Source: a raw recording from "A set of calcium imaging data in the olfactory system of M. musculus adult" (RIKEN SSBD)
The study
Olfactory sensory neurons and mitral/tufted cells were imaged in living mice during controlled nasal airflow and odor presentation. Series vary airflow rate, odor, odor dilution, and periodic versus continuous airflow.

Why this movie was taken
It is one trial of a concentration series in a tracheotomized mouse under artificial sniffing (one cycle per 0.6 s, inferred). GCaMP3 (brighter when calcium rises) is imaged in the olfactory bulb, in mitral/tufted cells, inferred to be dendrites in glomeruli. The odor, octylamine 1:900, is read from the file label; the label's 'Pna' is unexplained. Both panels show the same 509 x 24 µm strip (0.66 µm per pixel, enlarged 3x). Top: fluorescence, lightly smoothed. Bottom: dF/F against the mean of 48-53 s, blurred: black no change, red +30%, yellow +80%, white +150% or more, blue -25%, cyan -50%. There are 207 frames 0.106 s apart, each the mean of 3 scans, covering 48.0-69.8 s of a 73 s recording. Stimulus times were not recorded; onset near 55 s is inferred from sampled trials of the series, and the offset is unknown. There is no motion or bleaching correction, and the fixed color scale can clip.

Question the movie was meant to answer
Does calcium signal in this strip change around odor presentation at this dilution, and if so where, when, in which direction, and with any relation to the sniff cycle?

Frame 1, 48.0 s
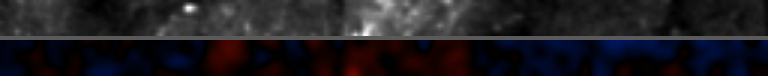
Mitral and tufted cells, the output neurons of the olfactory bulb, are in their pre-odor state here, with only weak calcium fluctuations. Each typically sends one apical dendrite into a single glomerulus, where its tuft receives glutamate from sensory axons that share one odorant receptor. Periglomerular and short-axon cells shape that input through inhibition, so a glomerulus can be excited, suppressed or left unaffected by an odor. GCaMP3 reports calcium entering through voltage-gated channels and glutamate receptors, and it is slow enough to smear individual spikes. The tracheotomy separates breathing from nasal airflow, so the artificial sniffs set when octylamine reaches the epithelium; airflow alone can also drive some sensory neurons.

The strip, about 0.5 mm long, probably crosses several glomeruli. One broad, textured patch of neuropil has the strongest resting fluorescence, reflecting dense labelling, higher resting calcium or both, and the small, very bright spot apart from it may be a cell body or a thick process. That patch and a smaller neighbour sit slightly above their baseline means, while much of the dim neuropil on one side sits slightly below. This could be ongoing or sniff-driven activity, but one frame cannot separate these from noise or slight movement.

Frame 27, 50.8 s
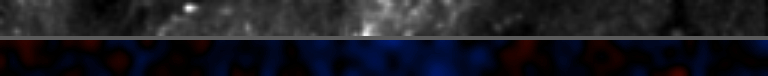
The mitral/tufted tufts already pulse once per artificial sniff, before any odor is expected. Calcium in the brightest patch, probably one glomerulus, rises about 8-11% above its mean and falls 9-12% below it every 0.6 s, peaking near 48.1, 48.7, 49.3, 49.9 and 50.5 s; at 50.8 s it is nearing another trough. Each rise takes roughly 0.2 s and each fall a little longer, as a brief burst of glutamate followed by calcium clearance would produce.

Airflow alone is the likely drive. In other mice, odor-free nasal airflow activated sensory axons in about half of glomeruli, and airflow-responsive mitral dendrites projected to about 80% [PMC13116878]. The pulse is strongest inside the patch and drops sharply at its border, to 2-5% in most other neuropil. The tissue shows only about 0.1 µm of sideways movement at this rhythm, so calcium entry is the better reading, although a small focus shift cannot be excluded.

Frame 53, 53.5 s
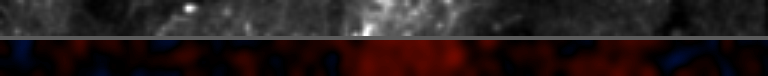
The mitral/tufted tufts keep pulsing at the sniff period, and the brightest patch behaves as one unit, as a shared glomerular drive would make it. Its calcium peaks 7-9% above the mean near 51.1, 51.7, 52.3, 52.9 and 53.5 s, with troughs 9-12% below it between them.

The other regions keep the same 0.6 s period but not the same timing. The dim neuropil and the tissue at the opposite end peak about 0.1 s after the patch, which is why the dim neuropil is slightly raised near 52.6 s while the patch is already low. Glomeruli that receive different receptor inputs could fire at different points in the sniff. A single rigid movement of the tissue would not give each region its own delay, so this favours airflow-driven input, with inhibition or calcium clearance making the troughs. The 53.5 s peak is no larger than earlier ones, so it is not evidence of an octylamine response.

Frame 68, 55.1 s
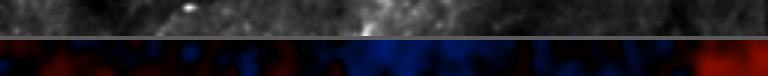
A separate glomerular region at the far end of the strip, beyond the dark gap, has just begun to be excited, and this may be the start of the octylamine response. Its dim neuropil stayed within about 3% of baseline through 55.0 s, then rose to roughly 12% at 55.1 s, more than any of its earlier fluctuations, with a fairly sharp border. The dim neuropil on the near side of the gap stays slightly below baseline, so a strip-wide brightness change cannot explain it. The timing fits the inferred onset near 55 s, and sensory axons releasing glutamate onto these tufts is the likely cause, but a single rise must persist or recur before it counts as a response.

The brightest patch keeps its regular 0.6 s pulse, peaking at 53.5, 54.1 and 54.7 s with troughs near 53.8, 54.5 and 55.0 s. At 55.1 s it is just leaving a trough of ordinary depth, which is not evidence of inhibition. The far-end rise therefore begins close to the moment when the next sniff's pulse starts.

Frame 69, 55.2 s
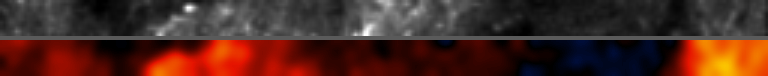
Octylamine has now probably reached the epithelium, because mitral/tufted tufts in three separate regions are being excited within about 0.1 s of each other. The far-end region jumps from about 12% to 50% above baseline, so its rise at 55.1 s was not a one-frame flicker. The neuropil around and beside the small bright spot goes from near baseline to about 10-40%, and its resting texture brightens in place, which favours calcium entry over tissue movement. The opposite end of the strip rises to about 14%, clearly beyond its earlier swings of a few percent.

The far-end glomerulus leads by about one frame, perhaps because its sensory axons are more sensitive to this odor or fire earlier in the sniff. Glutamate release from those axons is the likely drive, though an airflow change at onset could contribute. The brightest patch is only about 6% above its mean, as on any upstroke of its usual pulse, and the dim neuropil before the gap stays just below baseline, so the excitation is selective.

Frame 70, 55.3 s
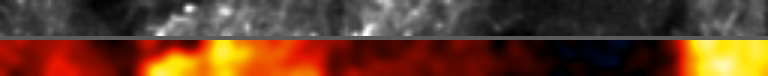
The odor-evoked excitation is still building in the same mitral/tufted tufts, as sustained glutamate drive within one sniff would produce. The far-end glomerulus has climbed over three consecutive frames to about 75-115% above baseline. Around the small bright spot, calcium now reaches 60-80% in places and has filled in up to an abrupt edge near the brightest patch. This active zone is roughly 120 µm wide, so it could be one large glomerulus or two adjoining ones. The opposite end reaches about 20%, a smaller response that keeps growing.

Near the edge of the zone, where calcium was only weakly raised a frame ago, small processes brighten in place, which supports calcium entry into individual dendrites rather than tissue shift. The uneven rise may reflect dendrites of different cells recruited at slightly different times. The brightest patch is about 13% above its mean, barely above its usual sniff peak, and the dim neuropil before the gap remains near baseline, so the drive respects glomerular boundaries. Only about a third of a sniff has passed since onset, so it is too early to say how the response follows the sniffs.

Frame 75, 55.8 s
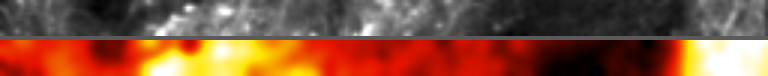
The mitral/tufted tufts have probably received a second sniff's worth of octylamine, stacked on calcium left from the first. Around the small bright spot, the active zone peaks near 55.4 s, eases by 55.6 s, then rises again at 55.7 and 55.8 s to roughly 45-125%. This second upstroke arrives one sniff after the first and keeps the pre-odor beat. The far-end glomerulus shows no clear trough: it climbs, pauses briefly near 55.6 s, then reaches 150% or more across nearly half its area, where the scale clips. Stronger sensory input and slow GCaMP3 decay could both produce this summation. The opposite end climbs more slowly, to about 34%.

The brightest patch now shows a weak response of its own. Its trough near 55.6 s stops about 6% above its mean, where pre-odor troughs fell 9-12% below, and it then reaches 25%, more than twice its earlier peaks. Weak sensory drive is likely, though light from excited tissue out of focus could add to it. The dim neuropil before the gap stays within about 6% of baseline, arguing against a uniform brightness change.

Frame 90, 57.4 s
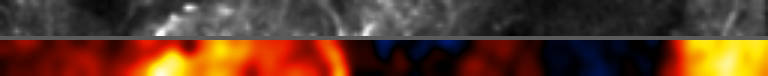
The mitral/tufted tufts have passed their peak but are still driven sniff by sniff. The far-end glomerulus and the zone around the small bright spot peak together near 55.9, 56.5 and 57.1 s, with the far end falling from about 135% to 120% at successive peaks and reaching about 80% on the downstroke at 57.4 s. The opposite end declines faster, from 37% at 55.9 s to about 12%. Receptor adaptation, presynaptic inhibition of sensory axons or waning odor could underlie these declines; the offset is unknown.

A thin curved process at the zone's border stands out from 56.4 s and holds about 40-55%, probably one dendrite with prolonged calcium, or one shifting into focus. It hardly pulses while neuropil on both sides does, which argues against tissue movement as the source of the rhythm.

The brightest patch stays weakly excited: it cycles between about 2% and 25% above its mean instead of around it, so the low value at 57.4 s is a raised trough, not a loss of response. The dim neuropil rises briefly to about 12% at 56.0 s and is back near baseline by 57 s.

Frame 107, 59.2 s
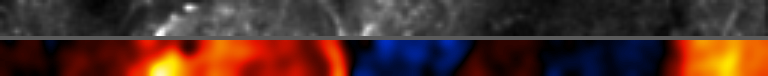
The mitral/tufted tufts stay excited about 4 s after onset, with a 0.6 s rhythm riding on a slow decline. The far-end glomerulus peaks near 57.7, 58.3 and 58.9 s and dips at 58.1, 58.7 and 59.2 s, with both peaks and troughs drifting down, to about 50-70% in the last trough. The zone around the small bright spot follows in phase.

The odor has also moved the timing of the pulse. The brightest patch now peaks about 0.07 s earlier in the sniff cycle than before odor, and the opposite end about 0.1 s earlier, while the period is unchanged. Octylamine input arriving on top of airflow drive, or changed inhibition, could do this; mitral cells in other work are known to advance their firing phase during odor [PMC7378796]. The pulse also becomes strongest in the newly excited glomeruli, with little sideways tissue movement, so sniff-timed glutamate release is the best explanation.

The brightest patch sinks back as its weak response fades: its troughs reach about 8% below the mean, no deeper than pre-odor troughs, so there is no sign of inhibition yet. The opposite end fades toward baseline.

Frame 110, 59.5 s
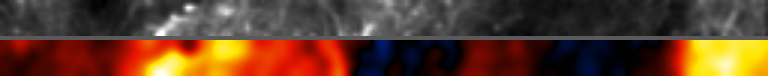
The mitral/tufted tufts have received another sniff's worth of octylamine, so sensory drive still seems to be arriving more than 4 s after the inferred onset. The far-end glomerulus rebounds from its 59.2 s trough of about 55% to 85% by 59.4 s and holds near 90% at 59.5 s, one sniff after its previous peak. Calcium also rises across the zone around the small bright spot. There a compact structure, perhaps a dendritic branch or small cell body, brightens in place to about 80-100%, which favours renewed calcium entry over displacement.

The brightest patch rises from about 7% below its mean to 6% above within 0.2 s, then is back at its mean by 59.5 s while the far-end glomerulus is still high. The patch therefore peaks slightly earlier in the sniff, and this lead argues against a single strip-wide brightness change. A rise of this speed matches its pulses before odor, and the 59.2 s dip was an ordinary trough rather than sustained inhibition. The dim neuropil before the gap stays only slightly below baseline.

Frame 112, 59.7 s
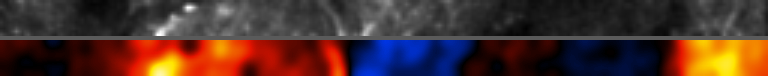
The mitral/tufted tufts are in the falling phase of another sniff cycle, with calcium clearing between bursts of glutamate. The brightest patch sinks across the whole tuft, from about its mean to roughly 12% below it and to 19% below in places. That is the depth of its troughs before odor, so it shows that the patch's weak extra excitation has gone; lateral inhibition from the excited glomeruli, through periglomerular or short-axon cells, is not needed to explain it. Neuropil just beyond the patch stays slightly above baseline, so the dip is regional.

The excited regions decline together: the far-end glomerulus from about 90% to 50-80%, and the zone around the small bright spot to about 10-60%. The compact structure that had just brightened loses much of its gain, so its calcium rise was brief, while the curved process still holds about 30-40%. The fall repeats the timing and speed of earlier sniff cycles, which calcium decay between bursts can account for, and little sideways tissue movement accompanies the rhythm.

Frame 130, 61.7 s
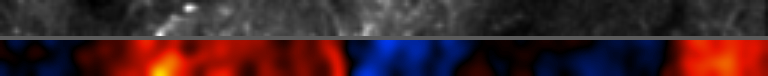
The mitral/tufted tufts are still excited more than 6 s after the inferred onset, but their response is waning beneath the sniff rhythm. The far-end glomerulus peaks near 60.1, 60.7 and 61.3 s at about 86%, 82% and 63%, with troughs near 47%. After the last peak it falls on, to about 25-40% by 61.7 s, below the earlier troughs. The decline probably reflects adaptation, presynaptic inhibition or fading odor.

The compact structure brightens in place at every peak, as repeated sniff-timed calcium entry would do. The curved process fades slowly to about 25% with little pulsing, while a process running obliquely below the small bright spot is still near 55%.

The brightest patch now peaks only 3-5% above its mean, against 7-11% before odor, while its troughs, about 11-13% below, are hardly deeper. Its average has therefore slipped about 4% below baseline. Weaker airflow-driven input or inhibition could do this; in other mice, suppressed mitral/tufted calcium was nearly always accompanied by reduced glutamate input [PMC8059884]. A slow focus change or bleaching remains possible.

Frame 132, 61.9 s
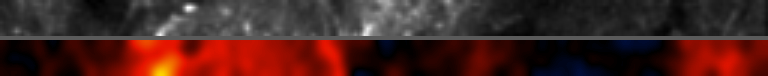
The mitral/tufted tufts have stopped cycling in unison: the far-end glomerulus keeps losing calcium just when the rhythm predicts its next peak. It falls from about 31% to 19% by 61.9 s, while the zone around the small bright spot makes a small rebound, from about 18% to 24%. A missed sniff-timed burst of glutamate would explain this, perhaps because octylamine is ending or receptors are adapting, but one absent or late peak cannot establish offset.

The brightest patch makes its next upstroke on schedule, from about 10% below its mean to 3% above within 0.1-0.2 s, and the weakly responding neuropil rises with it. The sniffs therefore continue, and what the far-end glomerulus lacks is its odor-driven share. Its fall while other regions rise also makes a uniform brightness change unlikely. The oblique process below the small bright spot pauses at about 55%, and near 70% at its brightest, after falling from over 80% at 61.4 s, so its dendritic calcium is also declining.

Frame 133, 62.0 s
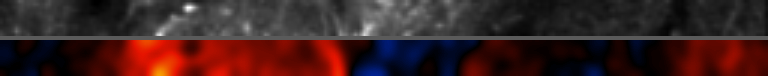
The mitral/tufted tufts of the far-end glomerulus still show no rebound, easing to about 10-15%, although the earlier rhythm predicted a peak near 61.9 s. Their calcium has roughly halved every 0.3 s since 61.5 s, as clearance without new input would do. That strengthens the case for a weak or missed burst of sensory glutamate, but a late one is still possible. The zone around the small bright spot keeps about 10-30%. The oblique process below the spot slips to about 45%, while the curved process at the border holds near 25-30%.

The brightest patch turns down from its latest small peak to about 4% below its mean, so its 61.9 s recovery was one sniff's pulse rather than a lasting release from inhibition. The dim neuropil before the gap stays at baseline, which argues against a uniform brightness loss. The patch's rise and fall match its earlier sniff-locked cycles in speed, so airflow-driven input with calcium clearance between pulses is a sufficient explanation.

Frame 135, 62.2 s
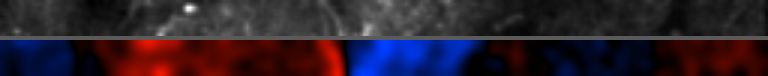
The mitral/tufted tufts have probably gone through a full cycle without a fresh burst of sensory glutamate at the far-end glomerulus. Its calcium slides on to about 4-10% above baseline, so the late rebound left open at 62.0 s did not come. A nearly unbroken fall since 61.3 s fits calcium clearing without renewed input, as waning odor or strong adaptation would produce, although the offset remains unproven. The oblique process below the small bright spot falls to about 20-30%, clearing at much the same pace.

The brightest patch sinks to about 16% below its mean, and 22% in places, somewhat deeper than its 9-12% troughs before odor, with a sharp edge against the curved process, still near 25%. Inhibition is possible, but the patch is lowest when its neighbors have lost most of their calcium, so direct suppression by their activity is not a neat fit; weaker sensory input or an after-effect of its own response could also hold it low. The opposite end is about 6% below baseline, within its usual trough range.

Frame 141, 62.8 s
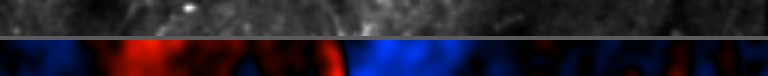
The mitral/tufted tufts of the far-end glomerulus have essentially returned to resting calcium, about 7.5 s after the inferred onset. Their signal has decayed smoothly since 61.3 s with a time constant near 0.5 s and no rebound, so effective octylamine drive there has probably ended through odor removal or strong adaptation.

The brightest patch meanwhile completes another cycle, reaching about 2% above its mean by 62.4-62.5 s and sinking to about 16% below at 62.8 s. Its 0.6 s rhythm therefore does not depend on the far-end response, and airflow-driven input could sustain it. The missing far-end rebound also shows that movement did not make that region's large earlier peaks. Averaged over a cycle the patch is about 6% below baseline, a small depression.

The active zone falls to about 0-20%. The oblique process below the small bright spot is down to about 15%, so its calcium has largely cleared. A second oblique process, on the other side of the spot toward the opposite end, still stands about 28% above baseline, and the curved one about 20%. Calcium may linger in both, although a lasting focus shift could look similar.

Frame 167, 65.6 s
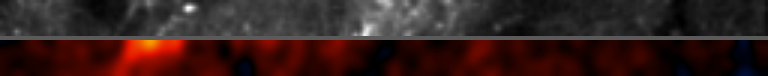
The mitral/tufted tufts have largely settled back to rest, which supports the view that effective octylamine drive ended near 62 s. The far-end glomerulus stays within about 3% of baseline to 65.6 s, and most of the active zone lies at about 0-20%.

The second oblique process does the opposite. It steps from about 28% to 40% at 63.0 s within one frame, then creeps to about 45-50%, and near 58% at its brightest. Renewed firing in one dendrite is possible, but the tissue has also drifted about 0.2 µm sideways from its pre-odor place, so a change in focus could have brought this process into view. The curved process fades from about 20% to 10%, as delayed calcium clearance would.

The brightest patch recovers: averaged over each sniff it climbs from about 6% below baseline near 63 s to within 1% by 65 s, with peaks again 8% above and troughs about 10% below. Its pulse also slides later in the sniff, back toward its pre-odor timing. Both changes follow the end of the odor response, and the recovery makes bleaching an unlikely cause of the dip.

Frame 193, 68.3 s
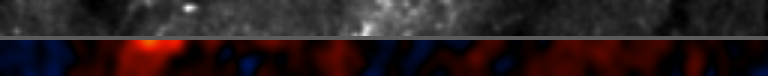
The mitral/tufted tufts are back in a near-resting state, with no renewed octylamine drive. The far-end glomerulus stays within about 7% of baseline through 68.3 s.

The brightest patch has returned to its pre-odor pattern. It peaks 10-11% above its mean and dips 8-11% below once per 0.6 s sniff, its average is back at baseline, and its timing is within about 0.02 s of where it was before odor. Airflow-driven input is thus still pacing this glomerulus, and the earlier shift in timing was temporary, as an odor effect would be. The opposite end again peaks about 0.1 s after the patch, so it is still near baseline at 66.0 s when the patch is already raised. Different delays in different regions argue against one uniform brightness change or a simple shared movement.

The second oblique process eases only slowly, from about 47% to 35%. That persistence suggests either prolonged firing in one dendrite or a lasting focus change, and the tissue has not drifted back, which favours the second.

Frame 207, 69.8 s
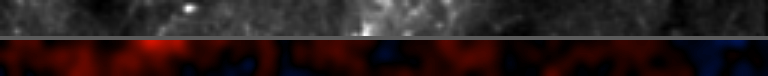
The mitral/tufted tufts end the recording near rest, still pulsing with the sniffs but with no sign of a second octylamine response. The far-end glomerulus finishes about 2% below baseline, so its odor-evoked calcium has cleared. The brightest patch rises about 11-13% at 68.5 and 69.1 s, falls 5% and 9% below its mean at 68.8 and 69.4 s, and is just past another peak at the end. This is the same period and size as before odor, so the rhythm belongs to the ongoing sniffs and not to octylamine. Airflow-driven sensory input is its most likely source.

The second oblique process fades from about 35% to 21%. Over the last seconds it tends to be low when the patch is high, the reverse of its neighbors. A slight rhythmic focus change at this one place could do that, and together with the lasting drift it makes a shift in focus the likelier cause of its raised signal, though prolonged dendritic calcium remains possible.

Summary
Mitral and tufted cells extend apical dendrites into glomeruli, where sensory axons excite them and local interneurons inhibit them. GCaMP3 follows the resulting calcium.

Before odor (48-55.0 s), the dendrites already pulsed every 0.6 s, most strongly in the brightest patch (about 10% above and below its mean). From 55.1 s the far-end glomerulus was excited, followed about 0.1 s later by the zone around the small bright spot and, more weakly, the opposite end. By 55.8-55.9 s the first was near or above 150%, clipping the scale, the second roughly 45-125%, and the opposite end about 37%. The brightest patch was weakly excited too, to 25%. The responses then declined beneath the sniff rhythm, the opposite end's fastest. Near 61.9 s the far-end glomerulus missed its expected peak, and by 62.8 s it was at rest, probably because odor drive had ended or adapted. The active zone fell with it, leaving a small residue. The brightest patch slid to about 6% below baseline near 62-63 s, then recovered by about 65 s. Sniff pulses continued to 69.8 s without a second odor response.

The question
The movie answers most of this. Calcium rose from 55.1-55.3 s strongly in two regions and weakly in the opposite end and the brightest patch; the strong responses lasted until about 61.3 s, and the dim neuropil before the gap stayed near baseline apart from a brief 12% rise at 56.0 s. A later decrease in the patch is small. The relation to the sniff is clear in period: 0.6 s before, during and after odor. During odor the pulse grew in the excited glomeruli and came about 0.07 s earlier in the brightest patch and 0.1 s earlier at the opposite end, then drifted back. Region-specific timing, sharp borders and little sideways movement favor calcium over tissue motion, as does work in which blocking sodium channels removed most respiration-coupled voltage signal from these tufts [PMC4429559]; a focus shift is not fully excluded. Without stimulus times, an airflow record or a blank trial, octylamine is the likely cause but unproven, and absolute sniff phase is unknown. One trial cannot show concentration dependence.

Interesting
1. The sniff pulse moved earlier during odor in weakly responding tissue (56-61 s) and returned by about 65 s. Mitral cells are known to advance their firing phase during odor [PMC7378796]. Confidence in the shift is high, in its cause moderate. Test it with a recorded airflow trace, blank trials and other dilutions.

2. The brightest patch was excited first (25% at 55.8 s), then depressed, lowest at 62-63 s, after its neighbors' drive had ended. An after-effect or reduced sensory input fits at least as well as lateral inhibition, since suppression elsewhere nearly always tracked reduced glutamate [PMC8059884]. Confidence is low to moderate, because a slow focus change fits too. Test it with a calcium-insensitive red marker, a glutamate sensor and local GABA receptor block.

3. The opposite end lost most of its response within about 3 s, while the far end kept well over half. Their receptors may adapt differently, or presynaptic inhibition may differ. The difference is fairly certain, the cause is not. Test it by imaging sensory axons and mitral/tufted dendrites together.

